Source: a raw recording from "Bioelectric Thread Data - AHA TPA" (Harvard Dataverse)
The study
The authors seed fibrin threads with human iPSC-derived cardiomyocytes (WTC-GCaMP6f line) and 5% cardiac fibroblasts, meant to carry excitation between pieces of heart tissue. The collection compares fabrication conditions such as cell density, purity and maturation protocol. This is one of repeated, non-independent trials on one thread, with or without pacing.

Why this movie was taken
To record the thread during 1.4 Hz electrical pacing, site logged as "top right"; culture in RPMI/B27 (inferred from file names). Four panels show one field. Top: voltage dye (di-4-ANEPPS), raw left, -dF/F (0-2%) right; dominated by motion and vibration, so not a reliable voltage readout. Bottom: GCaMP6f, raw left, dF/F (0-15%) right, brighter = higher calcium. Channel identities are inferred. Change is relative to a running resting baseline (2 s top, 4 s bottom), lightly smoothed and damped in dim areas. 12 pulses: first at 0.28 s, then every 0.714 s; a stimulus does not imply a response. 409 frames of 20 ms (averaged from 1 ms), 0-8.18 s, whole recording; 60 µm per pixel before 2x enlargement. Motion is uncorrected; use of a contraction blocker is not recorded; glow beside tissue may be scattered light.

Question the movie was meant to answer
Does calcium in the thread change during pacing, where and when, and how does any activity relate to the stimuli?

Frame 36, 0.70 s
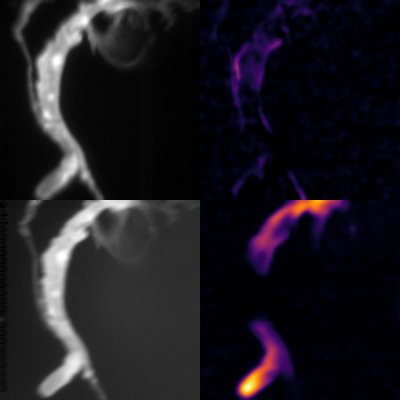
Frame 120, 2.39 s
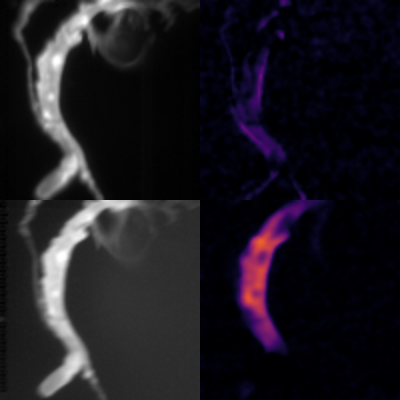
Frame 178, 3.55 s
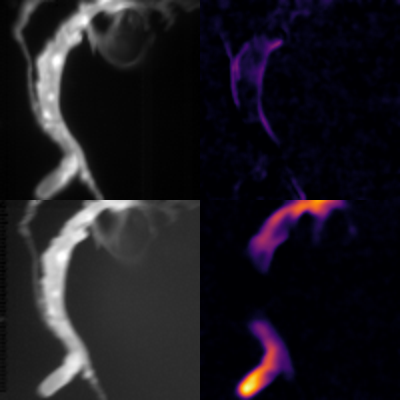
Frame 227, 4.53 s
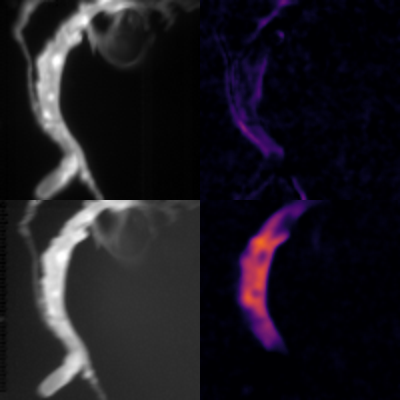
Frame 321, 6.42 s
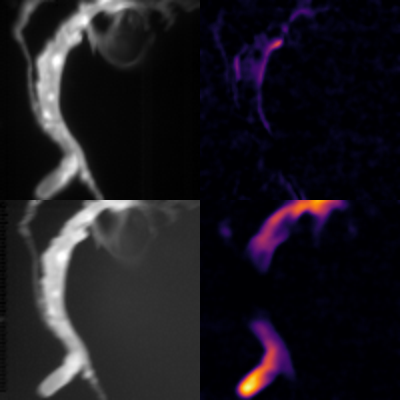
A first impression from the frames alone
The side strand fires rarely and slowly from one fixed spot, uncoupled from the paced thread. Seen: calcium rises at the same small spot on the side strand at about 1.05 s and again at about 6.1 s. Each time it creeps to the field edge over about half a second, visible at 1.16, 1.38 and 1.62 s and at 6.30, 6.42 and 6.54 s, while the main thread keeps its beat. Seven thread beats fall between the two starts. The strand shows edge signal in the di-4 panel on many ordinary beats, so it appears to be tugged by the thread without a calcium response. Inference: a weakly coupled cell group is either its own slow pacemaker, an extreme many-to-one follower of the pulses, or the site of a slow calcium wave relayed between cells without a normal action potential. Cardiac fibroblasts, or strain from the beating thread, could contribute. The notes report similar pairs 5-5.5 s apart in two other paced recordings and none in the unpaced ones, which hints that pacing promotes the events. All are trials on one thread.

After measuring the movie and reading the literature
Side strand fires seldom, apart from its thread
Beside a lab-grown heart-muscle thread whose calcium rises about once or twice a second under electrical pacing, a thin side strand gave its own calcium pulse only about every five seconds in all three paced films of this one thread, always starting at the same spot and then appearing at two more spots with long delays.

A thread of human stem-cell-derived heart muscle is paced at 1.4 Hz and shows one calcium wave per pulse. A thin strand beside its arch does not. Its calcium rises by 6% at one spot at 1.02 and 6.08 s, with noise of 0.13%, and not on the beats between.

The same spot starts all six events in the three paced films, and five of five events completed on film appear next at a second spot and then at the field edge. The delays are 0.14-0.36 s and 0.29-0.40 s. The reader's 'creep' is better described as separate spots with delays. I withdraw my earlier statement that whole zones fire together, since a spot is little larger than the blur. Timings come from raw images, so the running baseline of the processed panel did not make the events. The second camera gives no matching brightening at the two later spots, but is too dark at the first. It darkens slightly at the edge spot in five of five events, beyond event-free windows in two; I read nothing firm from that.

Does the strand keep its own time? The intervals are 5.06, 5.09 and 5.52 s, or 7.1, 8.7 and 9.9 pulses. Against independence, four of six starts follow a pulse by 0.03-0.11 s, a chance of about 1% for a window chosen afterwards; the unselected test gives p = 0.22. The 1.7 Hz film, with starts 0.53 and 0.33 s after a pulse, contradicts strict following. The delay from the local thread upstroke varies from 0.04 to 0.84 s. I therefore put a slow, weakly coupled automatic group at about 50%, and a follower or loosely nudged group at about 25%.

Neither of two unpaced films holds an event. The weak rise there is smaller than the glow in dark background and scores at most 0.20 on a detector that gives about 1 for real events. Pacing may matter, but session time, light and a moved thread end differ too, and all films are of one thread.

Speed of about 1-2 mm/s, perhaps double, and ordinary half-second transients favour delayed electrical spread over a chemical calcium relay, whose speed within single cells is 0.05-0.1 mm/s. Membrane voltage, coupling and cell type remain untested.

Unsynchronised stem-cell myocytes (PMC13271624), automatic sparse clusters and delays across weak bridges are in print. The dataset record does not mention this strand, and no source paper was found. What is left as new is one clear example in a paced thread, and the unexplained silence without pacing.

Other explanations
1) Follower of the pulses at a high ratio, strict or loose (a pulse or stretch tips a slow, nearly ready group over threshold): about 25%. For: points (a)-(c) in best_explanation. Against: 015, where interval/period is 8.66, 0.20 s from a whole number, and phases 0.90 and 0.56. A strict fixed phase is contradicted by 015; a loose one is not. 2) Input from outside the field or from an out-of-focus strand near A: about 12%. Against: A leads D by 0.43-0.76 s in 5 of 5; nothing above scatter on the lower strand. 3) Calcium wave relayed without action potential: about 7%. Against: 1.2-2.1 mm/s on the lower scale, over ten times the 0.05-0.1 mm/s within single cells in PMC13754233, ordinary transient duration. Calcium release that then triggers an action potential is open. 4) Artefact of motion, scatter or processing: about 3%. 5) Fibroblast calcium: about 3%; GCaMP6f was in the iPSC line and expression in the fibroblasts is not stated. Pacing link separately: pacing, order in the session, light or dye exposure, and the moved thread end are confounded, 3 paced against 2 unpaced.

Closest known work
Nearest opened: PMC13271624 (passages): hiPSC-cardiomyocytes with immature junctions beat out of synchrony by GCaMP. Same: poor coupling, separate timing. Differs: spontaneous culture, no pacing, no slow side group. PMC7789971 (passages): sparse hiPSC-cardiomyocyte clusters beat spontaneously about twice as fast as dense culture. Same: automaticity of small groups. Differs: this strand is slow, about 0.2 Hz. PMC5081362 (passages): simulated myofibroblast bridges between myocyte strands, example delays 18 and 67 ms, block above 1.2 mm. Same: delay at weak links. Differs: here 140-400 ms, measured. PMC6062622 (passages): spontaneous calcium release synchronises in rat trabeculae in isoproterenol and caffeine and can trigger a propagated contraction. Differs: release 0.3-0.7 s after each twitch. PMC13754233 (passages): within-cell calcium waves 50-100 um/s. PMC12666964 (abstract only, not opened): clinical parasystole, independent focus with entrance block. Left as new: such an episodic, poorly coupled group in a paced cardiac thread, with its delays; not the principle.

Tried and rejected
Processing as cause: dF/F uses a 4 s running baseline, smoothing and damping, so timings were taken from the raw panel, where all 6 events appear; 20 ms averaging cannot make 140-400 ms delays; enlargement and blur do limit the spatial reading, so the earlier idea that whole zones fire together is withdrawn. The excerpt (8.18 s) could make two events look regular and leaves one interval per movie. Shared motion: no matching brightening at B or D in the second camera; at A that test fails (nearly black; in 015 a single large drifting signal, slope 0.65; main event 1 at A also shows +0.68%, 99th percentile of event-free windows). Darkening at D is a hint of voltage or motion only. In 021, B also darkens by 0.43% in the one event tested. Strict phase lock: contradicted by 015 only, 2 of 6 events. Smooth creep: not supported, separated spots with delays, though dim cells between could be missed. Tugging without calcium response: di-4 beat modulation about 0.1-1.1% at A to D, motion plausible but not shown.

